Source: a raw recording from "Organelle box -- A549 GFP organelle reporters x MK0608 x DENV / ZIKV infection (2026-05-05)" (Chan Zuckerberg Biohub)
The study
Live A549 human lung adenocarcinoma cells, each well with one GFP organelle marker and one mCherry virus reporter, are filmed uninfected or infected with dengue or Zika virus, with the viral replication inhibitor MK-0608 or its solvent DMSO.

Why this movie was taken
It is one of 15 fields from well E4 (Zika virus plus DMSO), part of a systematic collection; uninfected wells with DMSO or 30 µM MK-0608 are the comparisons with this marker. Top left: GFP-SEC61B (endoplasmic reticulum), maximum projection that may not span the whole cell depth. Top right: label-free phase, one plane. Bottom left: mCherry pAL17, a ZIKV translocation sensor; from general knowledge, not the record, such sensors are anchored in the ER and enter the nucleus once cut by the viral protease. Bottom right: merge, GFP green, mCherry magenta. Spinning-disk confocal, 0.353 µm per pixel. Four frames, at 0, 6, 12 and 18 h after the first; virus was added a few hours before filming, dose not given. Cells can move, divide or detach unseen between frames. Display gamma 0.7, fixed contrast; bright parts can saturate. No bleaching, drift or focus correction was added. Fields may overlap and are not independent replicates.

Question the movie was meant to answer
Do the ER marker, the sensor's location and cell appearance change over 18 h in the Zika-infected well, and if so, when and in which cells?

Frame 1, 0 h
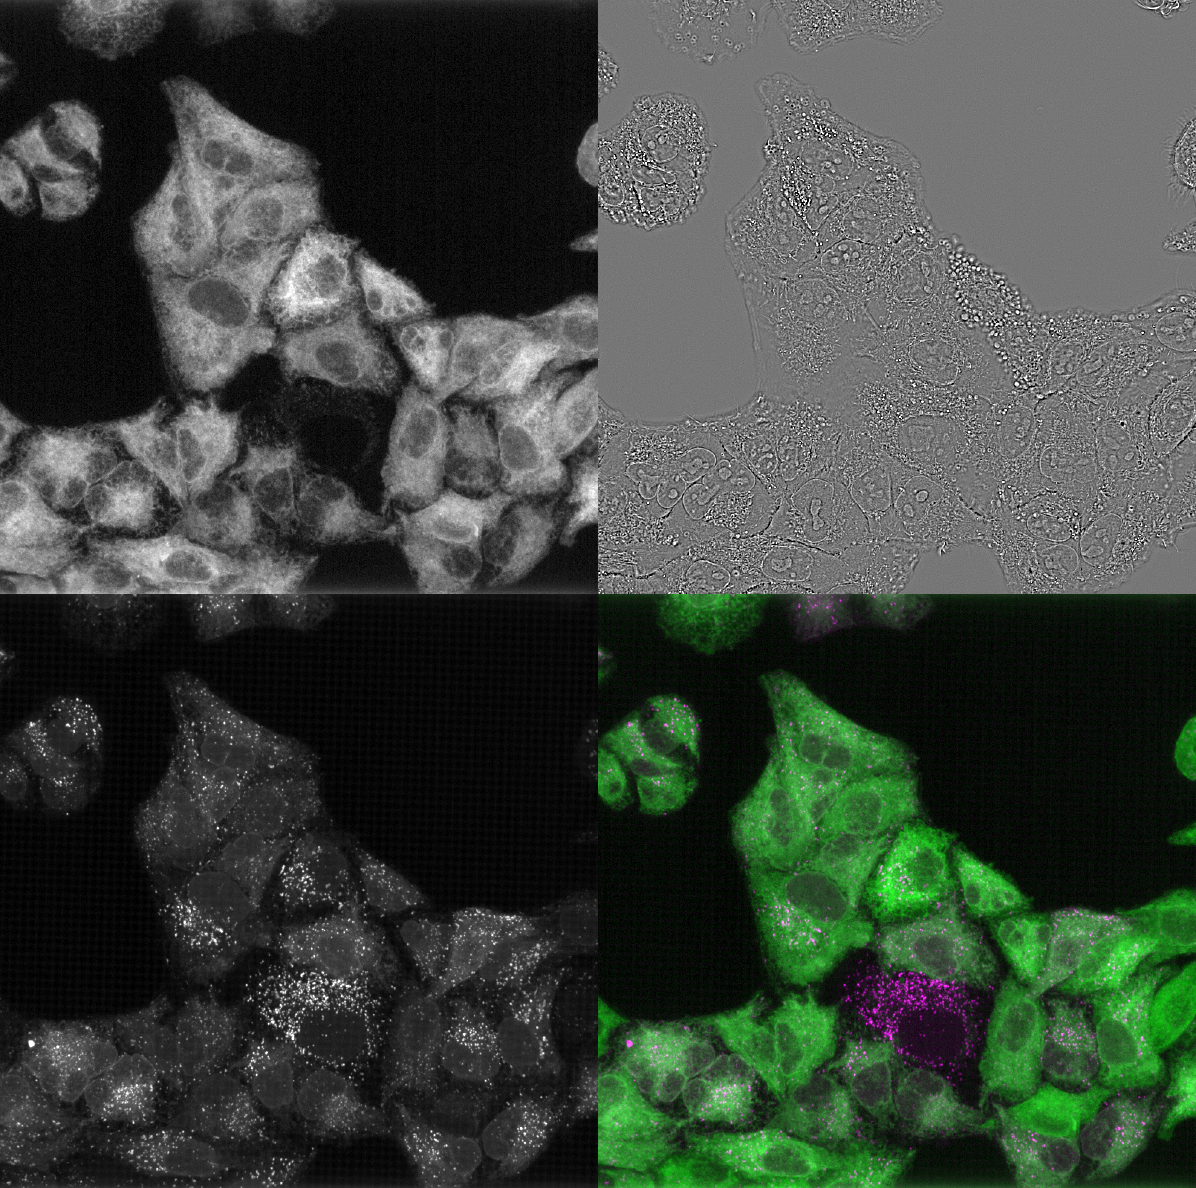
Zika virus, a positive-strand RNA virus, is known to translate its polyprotein at the ER and remodel ER membrane into replication sites, so these A549 cells carry a reporter for each side of that encounter. GFP-SEC61B, a subunit of the protein-translocating channel, marks the ER. The sensor should stay tethered to ER membrane until the viral protease cuts it and frees mCherry to enter the nucleus. The film asks which cells make that switch, and whether their ER reorganises with it.

At this first time point the epithelial cells look healthy, spread in cohesive islands with intact nuclei and clear nucleoli in phase. SEC61B fills the cytoplasm and rims the nuclei, the normal ER layout, although a few cells already concentrate it beside the nucleus; that could be early remodelling or just thicker cytoplasm. The sensor is mainly cytoplasmic, a faint haze plus puncta that may be mCherry accumulating in lysosomes. No nucleus clearly outshines its cytoplasm, so there is no convincing protease activity yet; weak nuclear haze is ambiguous in a projection. Expression varies: one central cell almost lacks SEC61B yet carries the brightest sensor puncta around a dark nucleus, so each cell is best compared with itself over time.

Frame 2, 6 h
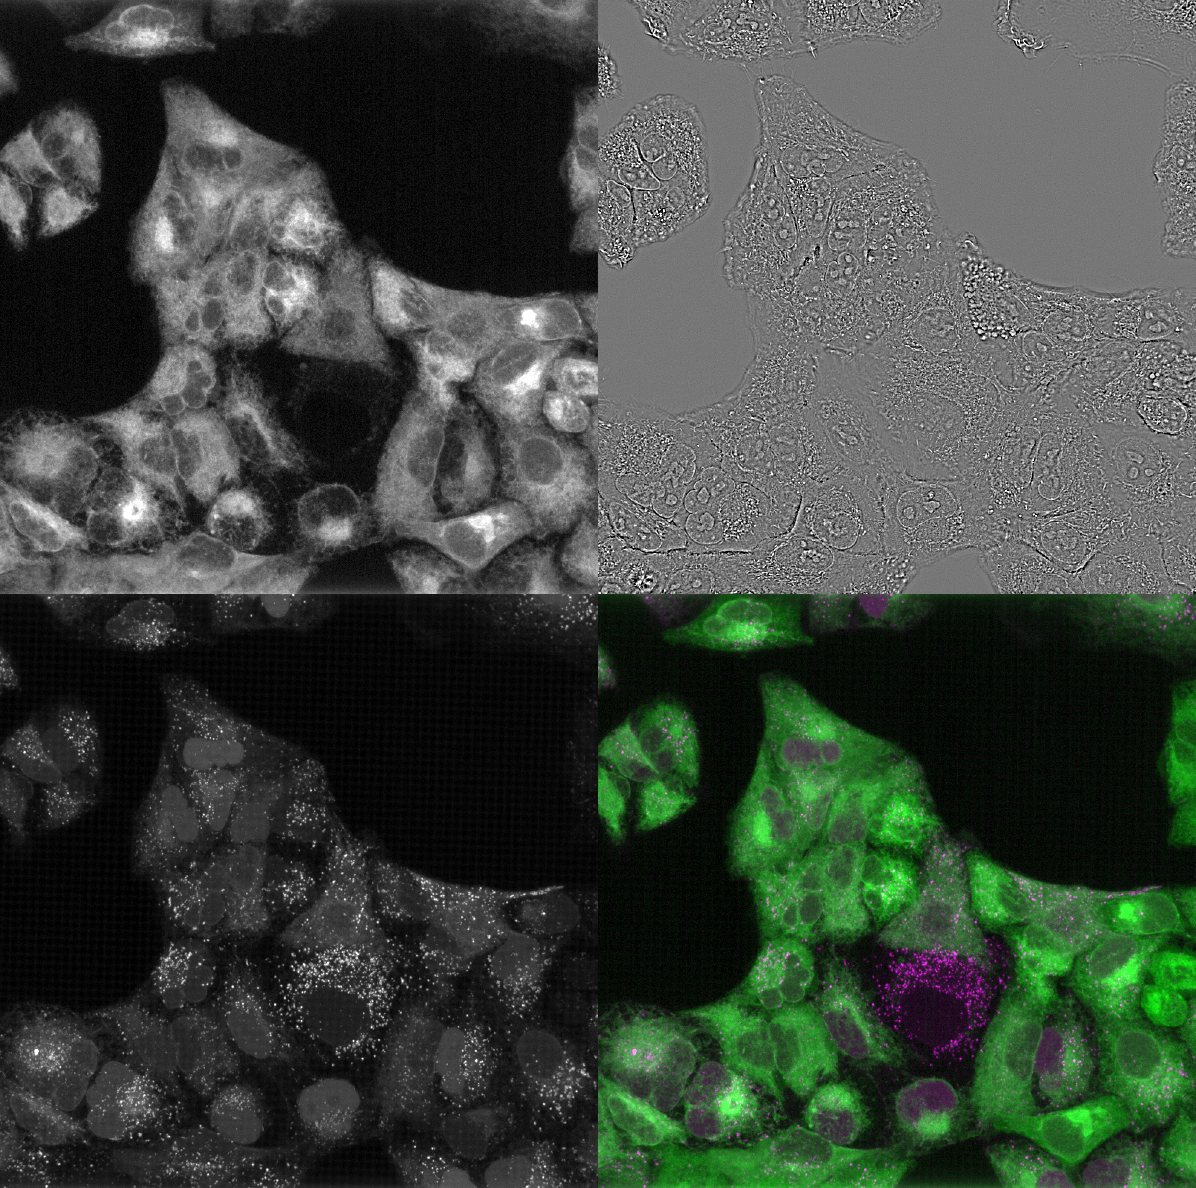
Zika protease has probably become active in many of these cells: mCherry now fills nuclei more brightly than the surrounding cytoplasm, as expected if the sensor has been cut from its ER anchor and imported. The switch is uneven. It is clearest in several cells along the lower island and in the cell with paired nuclear lobes near the island's upper tip, while the central SEC61B-poor cell keeps bright puncta around a dark nucleus, so it is uninfected, delayed or cleaving too little to detect.

The ER reorganises over the same interval. SEC61B gathers into dense masses beside nuclei, leaving a sparser peripheral network in some cells. This fits flavivirus remodelling of ER into replication sites, though cell rounding could also thicken the signal. Several sensor-positive cells show both changes, but some bright ER masses adjoin only weakly labelled nuclei, and six-hour sampling cannot order the two. Most cells remain spread, with no widespread death visible.

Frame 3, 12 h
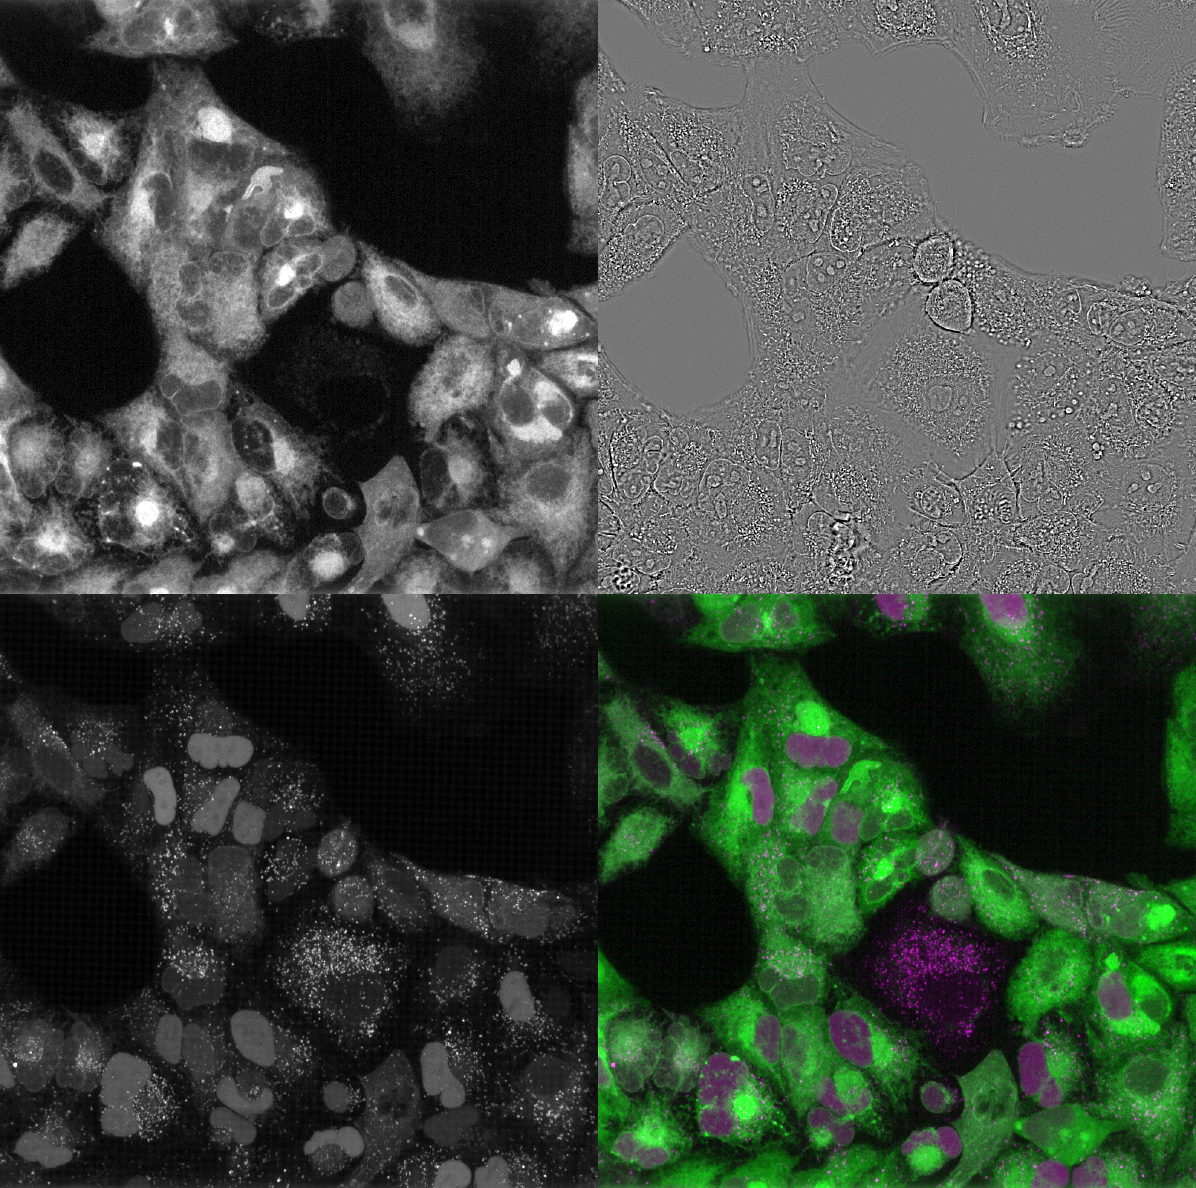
Protease cleavage has probably spread and built up: sensor-filled nuclei now stand out in a cluster near the upper island's tip, along the lower island, in a right-hand cell and in a large, spread cell that has moved in at the upper right. The central SEC61B-poor cell still excludes the sensor from its nucleus, and several spindle-shaped or spread cells also lack clear nuclear enrichment.

ER condensation has advanced in many of the same cells. SEC61B masses are more compact, and sensor-positive nuclei often bend into kidney or crescent shapes around them, as if the growing membrane mass were pressing on the nucleus; some lower-left nuclei, however, were already lobed around ER at the start. Many nuclear-negative cells keep an evenly spread ER, but dense ER also adjoins dark nuclei in a cell toward the right edge and in the central cell's upper neighbour, so the link is not strict.

Two similar round cells occupy the place of a spread neighbour of the central cell, probably its daughters, although rounding before death is possible. Their diffuse sensor need not report cleavage, because mitosis mixes nuclear and cytoplasmic contents. Debris and a small, shrunken sensor-positive cell in the lower island suggest local injury.

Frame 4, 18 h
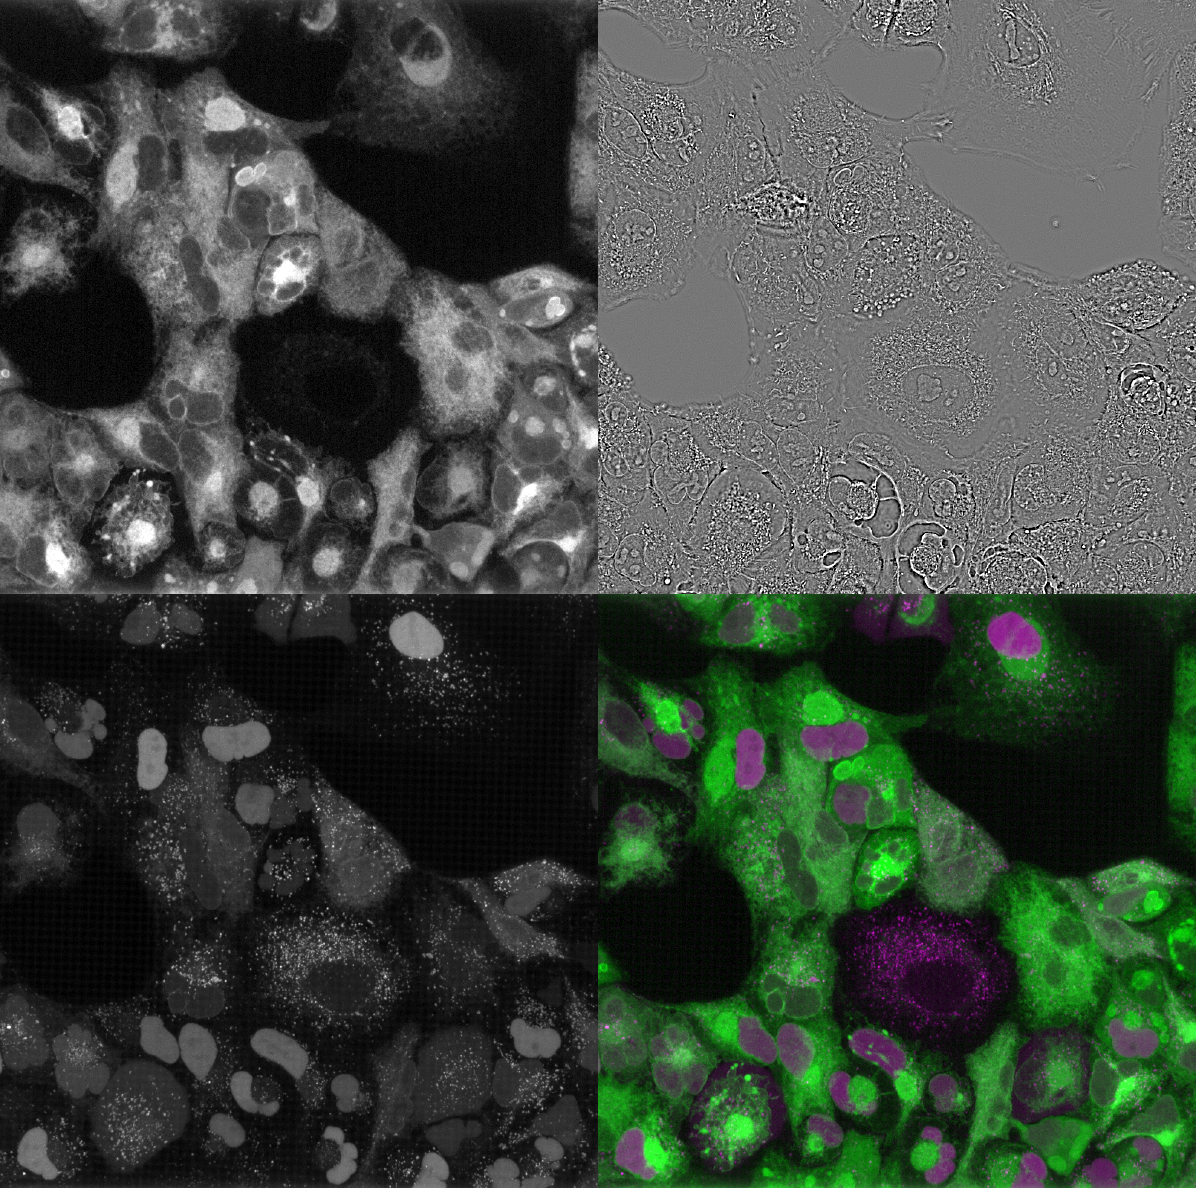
The infected state is deepening more than spreading. Several sensor-positive lower-island cells now hold SEC61B in a compact, rounded mass with a depleted periphery and a nucleus curved around it. Elsewhere condensed ER has resolved into smooth, bright globules. An upper-left cell has joined them, with sensor-filled nuclear lobes around dense ER.

Two large cells, one at lower left and one at lower right, have lost their nuclear sensor enrichment: mCherry now spreads through the cell body, while each keeps its dense ER mass. The lower-left cell holds most of its earlier mCherry, so its plasma membrane probably still retains protein. Its nuclear outline is no longer distinct, so mitosis is possible; the lower-right nucleus is still outlined, favouring a leaky envelope. Protease activity need not have fallen.

Damage is growing. Large clear compartments, apparently vacuoles, scallop lower-island cells whose nuclei still hold sensor. One sensor-positive upper-island nucleus is missing, with a granular, rounded body in its place. Many cells remain spread.

The two round cells are gone, and a spread pair with even ER and diffuse sensor lies nearby, favouring division over death. The central cell still excludes sensor from its nucleus, as does its dense-ER neighbour, so ER condensation alone does not report cleavage.

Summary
Zika virus translates and replicates its genome at the ER, so the infected cell's ER is both factory and target. SEC61B shows how that membrane is arranged, and the sensor should send mCherry into the nucleus once viral protease cuts it loose. At 0 h the A549 cells were spread, with ER filling the cytoplasm and no convincing nuclear sensor. By 6 h mCherry outshone the cytoplasm in several nuclei, and SEC61B was gathering beside many nuclei. By 12 h more nuclei had filled strongly, and many ER masses had become compact, with nuclei curved around them. By 18 h ER condensation had deepened, most clearly in the lower island, where some cells had a depleted ER periphery and vacuole-like clear compartments. Two large cells had lost their nuclear enrichment, and one sensor-positive upper-island nucleus had gone. Other cells stayed spread and sensor-negative, including the SEC61B-poor central cell, so neighbours responded differently. Probable division and migration also changed the population between frames.

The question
Largely answered for this field. All three readouts change. Sensor relocation and ER condensation first appear clearly at 6 h and strengthen at 12 h, mainly in the lower island, near the upper tip and in some right-hand cells. Dense ER (over 2.5 times the median cell signal) covers 1.4, 2.8, 4.6 and 6.8% of cell area at the four times. Strong diffuse sensor signal, mostly nuclear, covers 0.7, 0.5, 4.1 and 4.1% of the field, so it jumps by 12 h and then levels off. Visible damage is limited at 12 h and clearer at 18 h. Three uninfected fields (two with DMSO, one with MK-0608) show no such rise: dense ER falls in each and strong nuclear sensor does not build up, although cells crowd and divide. A second field of the infected well repeats both changes. Culture, crowding and imaging alone are therefore unlikely causes. Attribution to Zika protease still rests on known sensor design; a related ER-anchored reporter needed active protease to enter nuclei (PMC9640912). No viral antigen is shown. Six-hour gaps cannot order the two changes in single cells or reliably track every cell.

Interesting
1. ER masses often sit in nuclear hollows at 12 and 18 h. Remodelled membrane may press on the nucleus, but some nuclei were lobed around ER at 0 h, and uninfected cells also have lobed nuclei. Moderate confidence in the association, low in cause. Published work disagrees on the cytoskeleton: Zika ER clusters moved independently of microtubules and actin (PMC10754076), whereas in A549 cells one-sided clustering of flavivirus replication vesicles needed microtubules (PMC13288479). Test with frequent 3D imaging, a lamin marker and microtubule perturbation.

2. Sensor and ER can disagree. The central cell's upper neighbour has dense ER around a dark nucleus at 12 and 18 h, and its likely predecessor already had bright ER at 0 h. Infection timing, sensor level or virus-independent ER packing could explain this. The large upper-right cell is not a counterexample: its strong nuclear sensor goes with a dense ER crescent, despite an extensive network. Moderate confidence; test with NS3 and dsRNA staining plus an uncleavable sensor.

3. Two cells with nuclear sensor at 12 h show diffuse sensor by 18 h. In the lower-left cell most of the mCherry remains, suggesting redistribution rather than loss. The lower-right nucleus is still outlined, which favours a leaky envelope or pores over mitosis there; damage to nucleoporins during Zika infection is a candidate (PMC7354628). Low confidence in mechanism, and identities across the gap are inferred. Test with minute-scale imaging of DNA, lamin and a death dye.

